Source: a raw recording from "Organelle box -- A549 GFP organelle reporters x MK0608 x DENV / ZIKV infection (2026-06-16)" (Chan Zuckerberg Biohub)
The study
Live A549 human lung adenocarcinoma cells, each well carrying one GFP organelle marker and one mCherry virus reporter, are imaged with or without dengue or Zika virus, and with MK-0608 (blocks viral genome replication) or its solvent DMSO.

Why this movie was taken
It is one field of well A2, uninfected with DMSO, the control without virus or drug; nobody chose it for what it shows. Top left: GFP-TOMM20 (mitochondrial outer membrane). Top right: label-free phase, one plane, reconstructed from brightfield. Bottom left: mCherry pAL40, a dengue infection sensor; from general knowledge, such sensors sit in the endoplasmic reticulum and move to the nucleus once viral protease cuts them. Bottom right: merge, GFP green, mCherry magenta. Spinning-disk confocal, 0.353 µm per pixel. Only four frames, 0, 6, 12 and 18 h after the first, so cells can move, divide or detach unseen. GFP is a maximum projection that may not span the whole cell depth. Gamma 0.7, fixed contrast, bright parts can saturate; bleaching, drift and focus are uncorrected. Fields of one well may overlap.

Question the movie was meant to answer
Without virus or drug, how do the mitochondria, the sensor's distribution and the cells look over 18 h, as a baseline for the other wells?

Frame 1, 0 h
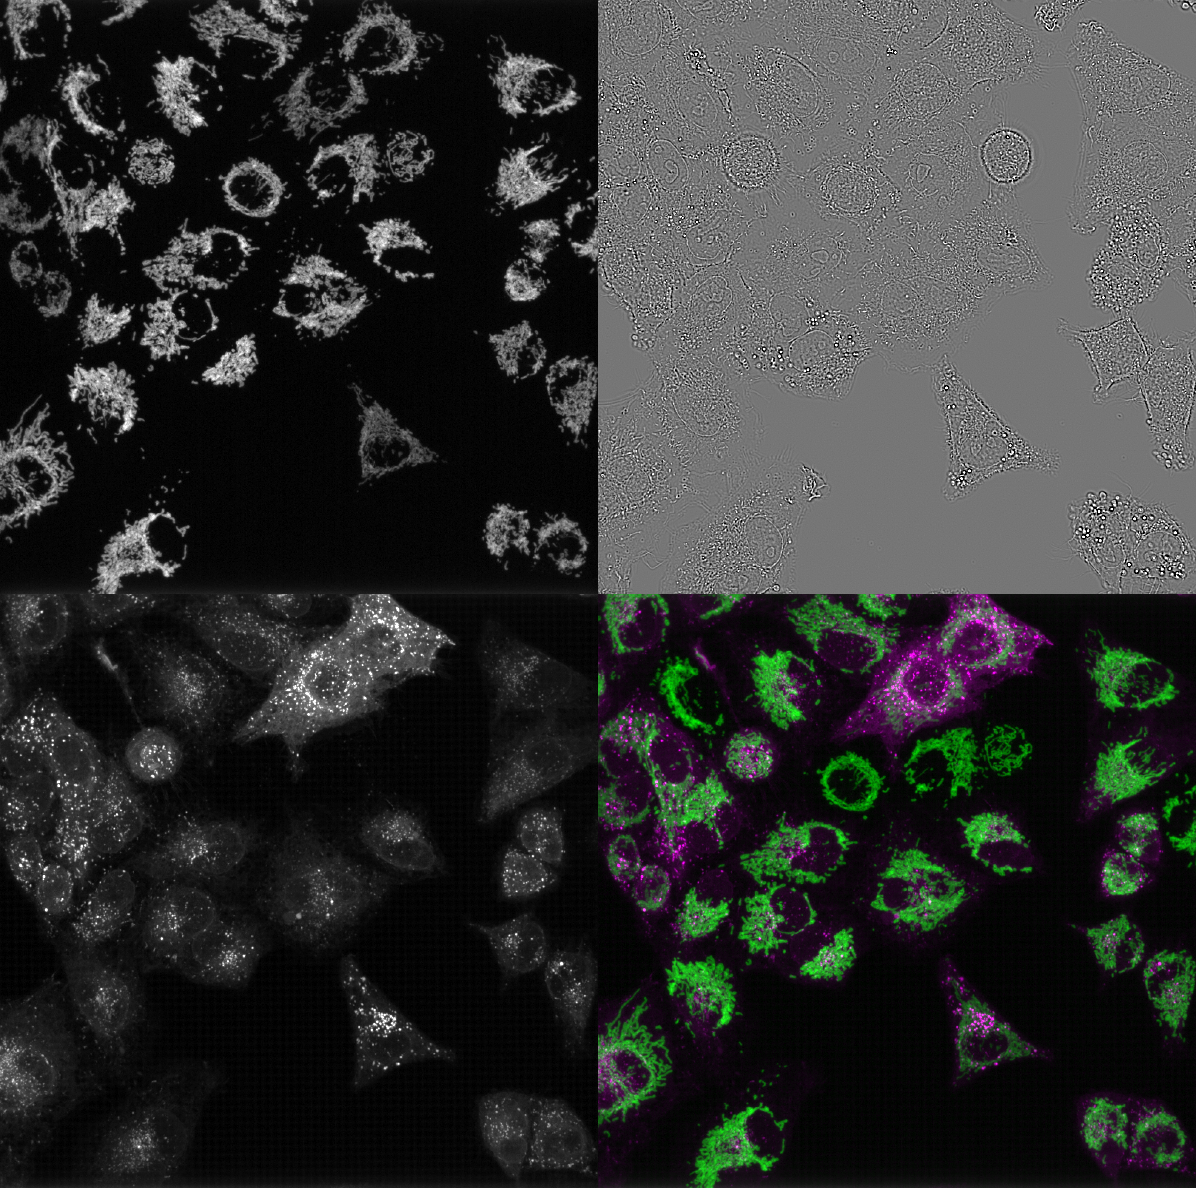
These A549 cells form a loose, subconfluent epithelial sheet in which each cell spreads on the substrate and keeps its mitochondria around the nucleus. TOMM20, part of the import gate of the mitochondrial outer membrane, outlines dense tubular networks, often massed on one side of the nucleus with short tubules reaching outward. Such networks are normally remodelled by fusion, fission and transport along microtubules.

The pAL40 sensor should stay outside the nucleus unless dengue protease cuts it. With no virus here, the movie tests how stable that resting pattern is, and how much cells vary on their own. At this point most nuclei look dimmer than the surrounding cytoplasm, as expected for uncut sensor. The sensor is not purely reticular, however: many cells hold bright puncta, often clustered beside the nucleus. These are probably lysosomes or other compartments where acid-resistant mCherry accumulates, though aggregates are possible. Expression differs widely, from two very bright neighbours to cells with almost none, so brightness alone could not report infection.

Most cells look healthy, some with many refractile vesicles or droplets. Two are round in phase, with mitochondria dispersed through the cell body; they are probably in mitosis, but without visible chromosomes, detachment or early death remains possible.

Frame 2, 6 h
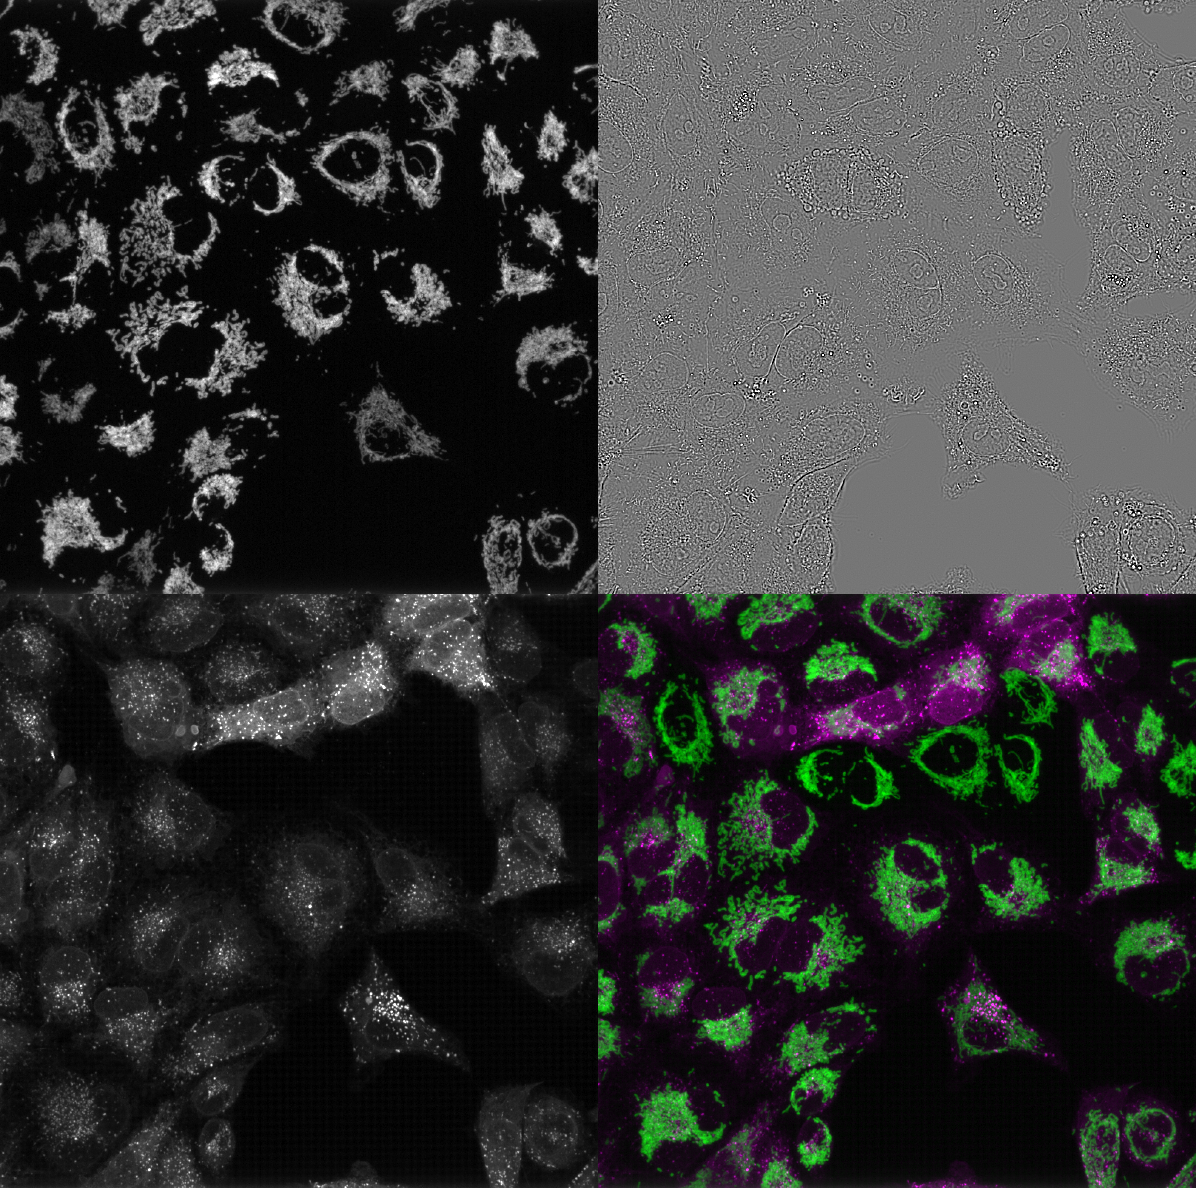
The uninfected cells appear to be dividing and migrating while their mitochondrial networks stay intact. They also cover more substrate, as cell-free area falls from about 23% to 13% of the field. Neither round cell remains. The three sensor-poor cells of that neighbourhood now number about five, two of them side by side with mirror-image TOMM20 crescents around adjacent nuclei and a straight boundary between them in phase. This fits daughters of a recent division, making mitosis the likelier reading of the earlier rounding, although six unseen hours prevent tracing of parents or exclusion of migration. The strongly expressing pair has likewise given way to a cluster of about four.

In that cluster, several nuclei now hold a sensor haze close to that of nearby cytoplasm, where the two bright nuclei at 0 h had about half to three-quarters of it. A bright rim marks the nuclear envelope, which is continuous with the ER, so the sensor is still on membrane. There is no virus here to supply protease. Compact, thick cells with ER above and below the nucleus could give this haze; some soluble mCherry, perhaps mixed in during mitosis, is another guess.

The isolated triangular cell barely moved and kept its puncta clustered beside a dark nucleus, so these compartments can persist for hours. Mitochondria elsewhere remain tubular, without widespread fragmentation.

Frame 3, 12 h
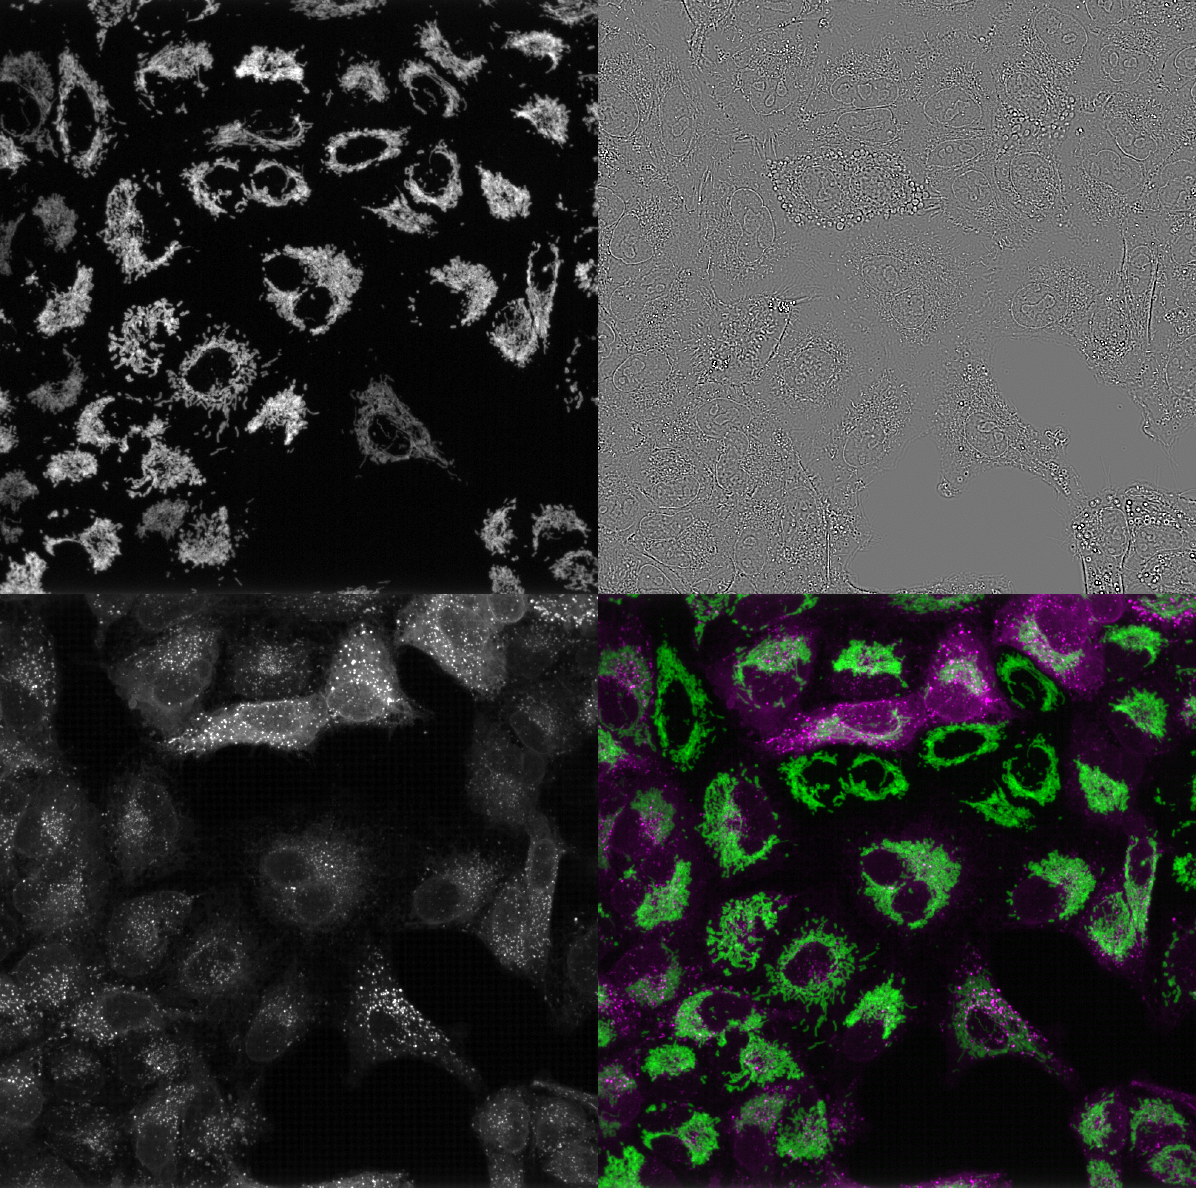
The uninfected cells keep migrating, spreading and probably dividing, and cell-free area has fallen to about 9% of the field. One flattened cell left of the central cell is probably in mitosis: phase shows a row of coarse streaks like a chromosome plate, no nuclear outline is visible in phase or sensor, and its TOMM20 mitochondria are loosely scattered. Elsewhere mitochondria are reshaped along with the cells but stay mostly tubular, with short rods at the edges of some networks, so ordinary movement does not require widespread fragmentation.

The central cell holds two round nuclei within one TOMM20 network, as it appeared to at 0 and 6 h, so it is probably binucleate. The sensor-poor pair keeps two TOMM20 sets around two nuclei, rimmed by refractile vesicles. The boundary seen at 6 h is not resolved now, but sister cells still pressed together remain likelier than one binucleate cell. The vesicles could be lipid droplets or swollen endosomes. The whole sensor-poor group now numbers about six.

Both nuclei of the binucleate cell are clearly dimmer than the surrounding cytoplasm and outlined by a sensor-bearing envelope, as is the triangular cell's nucleus. Even in the strong expressers the nuclei look dimmer than, or at most equal to, nearby cytoplasm. The sensor therefore behaves as uncut, with the apparent nuclear level varying between cells and with how much thin or thick cytoplasm lies beside the nucleus.

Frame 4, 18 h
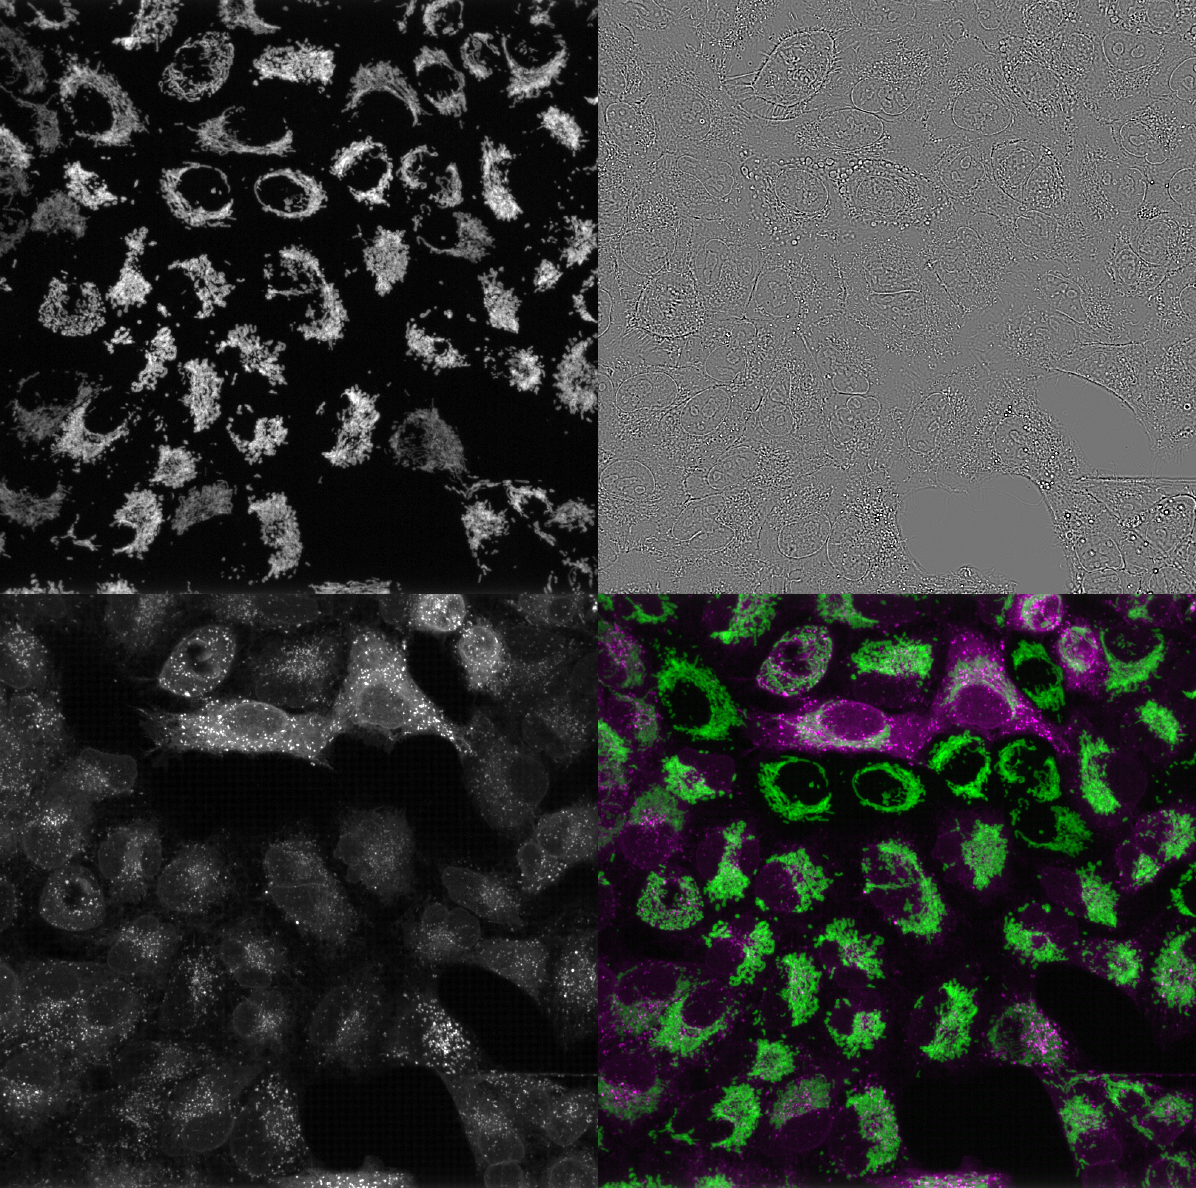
The uninfected culture is still proliferating and closing its gaps, with cell-free area now about 5% of the field. Two cells have partly rounded up, each with TOMM20 mitochondria dispersed around the cell body, coarse phase streaks where condensed chromosomes probably lie, and the sensor excluded from that zone. Thin processes resembling retraction fibres still hold the upper one to the substrate. Mitosis is the likeliest reading, although no separation is caught. The lower one holds short mitochondrial pieces, consistent with the fission known to accompany mitosis in other cells, whereas the upper keeps thin tubules, so fragmentation differs even between probable mitotic cells. Spread cells keep mostly tubular networks or short rods.

The sensor-poor crescent pair now forms two well-separated TOMM20 rings with separate outlines, as expected of sister cells moving apart, and its rim of vesicles is less complete. Nearby, two other sensor-poor nuclei are pressed together along a curved boundary with a TOMM20 arc on either side, probably another recent division. In the central cell a sharp line now runs between the two nuclei in phase and sensor, with mitochondria along it. Pressed nuclear envelopes or a membrane between two cells would both look like this, so binucleation is less certain.

The triangular cell has lost its long tail as neighbours spread around it, yet keeps its puncta. The elongated strong expresser and its neighbour now have nuclei at about 0.6 of nearby cytoplasmic sensor, each with a bright envelope, so their higher relative nuclear signal at 6 h did not persist.

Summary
Uninfected A549 cells spread, migrate and proliferate while continually reshaping their mitochondria, which fusion, fission and microtubule transport are known to do. Cell-free area fell from about 23% of the field at 0 h to 13, 9 and 5% at 6, 12 and 18 h, with more cells in view, though migration also contributed. TOMM20 marked mostly tubular networks around or beside nuclei throughout, with short rods in some cells.

Two cells were round at 0 h and gone as round cells by 6 h. One probable mitotic cell with plate-like streaks was present at 12 h and two at 18 h, with dispersed mitochondria and, at 18 h, a central zone lacking sensor. No separation was caught. The sensor-poor group grew from about three cells to about five by 6 h and six by 12 h, consistent with division. Its crescent pair had a boundary at 6 h and separate rings by 18 h, when a second closely pressed pair had appeared.

The uncut sensor stayed largely outside the nucleus and outlined the nuclear envelope. Strong expressers had a relatively higher nuclear haze at 6 h, which fell to about 0.6 of nearby cytoplasm by 18 h. Puncta persisted, notably in the triangular cell.

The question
The movie answers this largely. All four frames support a baseline of mostly tubular, perinuclear mitochondria without widespread fragmentation, in spread cells that increasingly fill the sheet. Rounding with dispersed mitochondria occurs without virus (0 and 18 h), so it cannot by itself indicate infection.

The sensor baseline is heterogeneous in brightness and rich in puncta, but its nuclear level does not rise over time: the median nuclear-to-cytoplasmic ratio of the sampled cells stayed near 0.8 to 1.0. In a dengue-infected, solvent-treated field most nuclei became uniform bright bodies by 18 h, typically about tenfold above their cytoplasm. Faint nuclear haze here is thus readily separated from that response, although weak or early cleavage would need ratios compared with this spread. A related ER-anchored dengue sensor likewise showed no nuclear increase in mock-infected cells (PMC9640912). One field at six-hour intervals cannot give division or death rates.

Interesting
1. Nuclear haze reaches cytoplasmic level in some uninfected cells, most clearly in compact strong expressers at 6 h, then declines. ER above and below the nucleus in thick cells is the likeliest cause; a little soluble mCherry is possible. I am confident that it differs from the infected pattern, less so of its cause. Confocal stacks with a nuclear dye and a cleavage-resistant sensor would separate these.

2. The central cell appears to hold two nuclei in one TOMM20 network from 0 to 12 h, suggesting failed cytokinesis or fusion before filming. Confidence is moderate, and lower at 18 h, when a sharp line between the nuclei could be a cell boundary. Membrane and DNA dyes with imaging every few minutes would test this.

3. Refractile vesicles rim compact paired cells, including the crescent pair at 6 and 12 h and other pairs at 0 h, and look less complete once the crescent pair separates. This may accompany recent division and thickness, or reflect lipid stores or swollen endosomes. The association is suggestive only, and focus may contribute. A neutral-lipid dye plus an endosome marker in live cells would distinguish them.

